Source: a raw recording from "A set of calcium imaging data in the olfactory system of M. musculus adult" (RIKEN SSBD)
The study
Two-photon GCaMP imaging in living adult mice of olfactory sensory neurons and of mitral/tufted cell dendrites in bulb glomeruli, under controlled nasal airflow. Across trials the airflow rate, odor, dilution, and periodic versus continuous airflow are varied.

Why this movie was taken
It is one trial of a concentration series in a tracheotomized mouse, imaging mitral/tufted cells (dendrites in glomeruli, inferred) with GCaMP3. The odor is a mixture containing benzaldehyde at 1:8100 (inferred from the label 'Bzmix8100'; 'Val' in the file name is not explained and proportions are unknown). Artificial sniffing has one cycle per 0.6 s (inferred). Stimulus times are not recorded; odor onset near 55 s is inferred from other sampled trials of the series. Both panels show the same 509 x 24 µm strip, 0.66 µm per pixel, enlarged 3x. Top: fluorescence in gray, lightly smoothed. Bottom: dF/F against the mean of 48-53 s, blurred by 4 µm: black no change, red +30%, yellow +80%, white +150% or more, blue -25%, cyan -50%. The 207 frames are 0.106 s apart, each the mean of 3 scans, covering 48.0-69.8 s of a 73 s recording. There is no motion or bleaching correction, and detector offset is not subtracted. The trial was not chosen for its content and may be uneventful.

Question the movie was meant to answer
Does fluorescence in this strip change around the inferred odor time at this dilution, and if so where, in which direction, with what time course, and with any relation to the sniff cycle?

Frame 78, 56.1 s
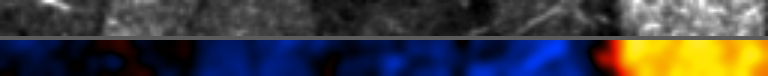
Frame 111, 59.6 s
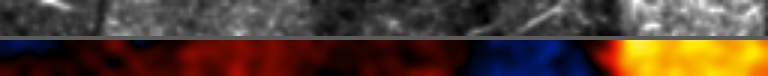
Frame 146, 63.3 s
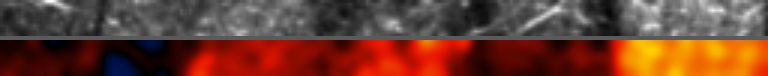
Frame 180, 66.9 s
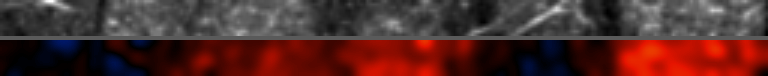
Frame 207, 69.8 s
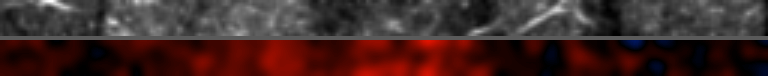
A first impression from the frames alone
The odor-excited glomerulus's residual sniff ripple becomes antiphase to the other tissue and stays so after recovery. Seen: before 55 s this glomerulus brightens and dims with its neighbours. Afterwards it is relatively high at 66.9 s when the left half and the process's patch are low, and low at 67.3 s when they are high. The opposition persists weakly at 69.4-69.8 s, with calcium near baseline. Inference: sniff-timed inhibition, altered airflow drive after strong odor, or a changed focal plane that reverses the sign of a pulsation artifact. Fine mottling here and neuropil borders to the left look altered late in the movie, so the artifact is a serious rival.

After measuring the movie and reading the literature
After odor, one glomerulus pulses opposite its neighbors
In one recording from a mouse's smell center, a cluster of nerve-cell branches that first pulsed with every artificial sniff in step with its neighbors began, as a strong response to odor ended, to pulse exactly opposite to them, and was still doing so as its calcium neared its starting level; the cause is unknown.

First, what could not be tested: this is one glomerulus in one trial of one mouse, without other movies, blanks, nasal pressure, odor-off time or a structural channel. Repetition and mechanism are open.

Before the odor the whole strip brightens and dims together once per artificial sniff, every 0.600 s. The right-hand glomerulus joins in: its ripple is about 15% of resting fluorescence and correlates with the reference at +0.94. During the inferred odor period its fluorescence rises to about 2.8 times baseline; the ripple grows to 42% and its peak moves gradually earlier.

At 61.6-61.8 s the large ripple collapses within one cycle to about 6% and reappears upside down. All 13 of 13 following cycles lie near 180 degrees (mean 176, SD 10), against 0 of 11 before odor. All 17 of 17 columns inside the glomerulus invert and 0 of 75 outside do. The ripple then grows as the odor tail fades (Spearman -0.72 over 13 cycles), although over the last six cycles there is no relation and the last three fall. The observation is confirmed and was understated in size; 'after recovery' is too strong, since mean fluorescence is still 1.15 times baseline in the last counted cycle.

Artefact is a weak but open rival. Sniff-locked in-plane motion is at most 0.11 displayed pixel (about 0.07 micrometer), though in the process patch it rises late. Injected shifts up to ten times larger are detected and leave the ripple unchanged. The dark gap excludes a detector offset. The glomerulus's texture changes after odor and has a small sniff-locked component, but near quadrature to the ripple and not reversing with it. Excerpting, three-scan averaging and smoothing treat the strip uniformly and could not invert one glomerulus.

Seen: a regional reversal of sniff-locked GCaMP signal. Inferred: I favor loss of the glomerulus's own airflow-driven excitation, unmasking sniff-timed inhibition (about 40%). Residual odor washed out by clean-air pulses remains possible, and the late ripple map slightly favors it (r 0.81 versus 0.61). A half-cycle delay cannot be told from inversion.

Nearest opened paper is PMC7378796, on odor-evoked phase advance and inhibition in mitral/tufted cells; adaptation lasting minutes and airflow-driven activity are also known. What is left as new is the abrupt, lasting post-odor antiphase state. The likely source paper could not be opened and may plot this trace. Decisive tests: the other dilutions, blank and continuous-flow trials, receptor-terminal imaging and a red structural marker.

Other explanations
1. Residual odor (about 25%): odorant leaving the mucus drives R while flow is off and each clean-air pulse washes it out. For: slow tail to about 69 s; late ripple map fits the post-odor excess (r 0.81 versus 0.61). Against: ripple grows while the tail falls. Not excluded.

2. Excitation delayed by half a cycle, e.g. a late mitral subset (about 20%). For: fine texture in R changes (correlation to pre-odor template 0.98 to 0.85). Against: phase jumps rather than drifts. Not excluded.

3. Pulsation or focus artefact with reversed sign (about 12%). Against: 0 of 75 outside columns invert; the adjacent process keeps template correlation 0.99. In-plane motion: fitted sniff amplitude is at most 0.11 display px (about 0.07 µm); injected shifts of 0.5 and 1 px are recovered at 0.46-0.96 px and leave R's 9.7% ripple unchanged. For: horizontal sniff motion of the process patch rises from 0.045 to 0.108 px after 65 s; R's texture has a small sniff-locked component, 0.082±0.015 before and 0.048±0.015 late, in units of its total pre-to-late change. That component sits near quadrature to the ripple (-77 to -125 deg), is largest before odor and does not reverse with it. Texture had moved 0.34 of the way during odor without inversion. G3 and G4 textures also change somewhat (to 0.93-0.95 and 0.91-0.93) without inverting. Axial motion remains untested by a calcium-insensitive marker.

4. Detector undershoot or additive offset (below 3%). Against: R swings -1.5 to -2.5 units while the dark gap beside it stays at +0.06 to +0.16.

5. Processing (below 3%): the movie is a two-panel excerpt with 3-scan averaging, light smoothing and a dF/F baseline. The finding is in the gray panel without dF/F and survives all detrending orders; averaging or excerpting acts on the whole strip alike and cannot reverse one glomerulus. Aliasing of a faster rhythm could in principle add ripple, but would have to match 0.600 s and enter R alone.

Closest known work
Nearest opened: PMC7378796 (passages and one 12,000-character section). Same: sniff-locked mitral/tufted calcium and spikes; odor advances putative mitral-cell phase, as R advances during odor here; inhibition shapes timing. Left as new: a one-cycle switch to antiphase of a whole glomerulus at odor end, lasting 13 cycles. Not found in the parts read.

PMC3610170 (passages): glomerular mitral/tufted GCaMP2 with sniff-locked, habituating responses. Differs: offset effects ascribed to sniff bursts; the searched terms found no antiphase state.

PMC4585128 (passages): responses reduced for minutes after 30 s of odor, attributed to receptor-neuron adaptation. Same: post-odor loss of drive. Differs: amplitude, not phase.

PMC3027679 (passages): controlled nasal flow in rats; airflow alone drives some mitral/tufted cells. Differs: flow-rate effects.

PMC5179112 (passages): responses gated by respiration, with net phase shifts. Differs: optogenetic input, mitral-layer units.

PMC4672005 (passages): mitral/tufted temporal profiles change with adaptation. Differs: spikes during odor.

PMC5719977 (passages): slow mitral adaptation to background odor. Differs: no sniff phase in the passages read.

Iwata et al. 2017: not available, not opened.

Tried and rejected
Lateral motion: rejected, with injected-shift positive control (the first attempt in a check failed on a library argument). Additive scan-line offset: rejected by the dark gap. One part of R dominating: rejected, all blocks and columns invert. Multiplicative strip-wide artefact: rejected, ripple changes independently by region. Gradual drift through 180 deg: rejected, one-cycle jump. Focus change along the pre-to-late texture axis: not supported, quadrature and not reversing, but does not exclude all axial motion. Second harmonic, inversion versus delay: uninformative. Ripple maps, residual odor versus inhibition: not decisive, slightly favor residual odor. All 10 literature searches used.

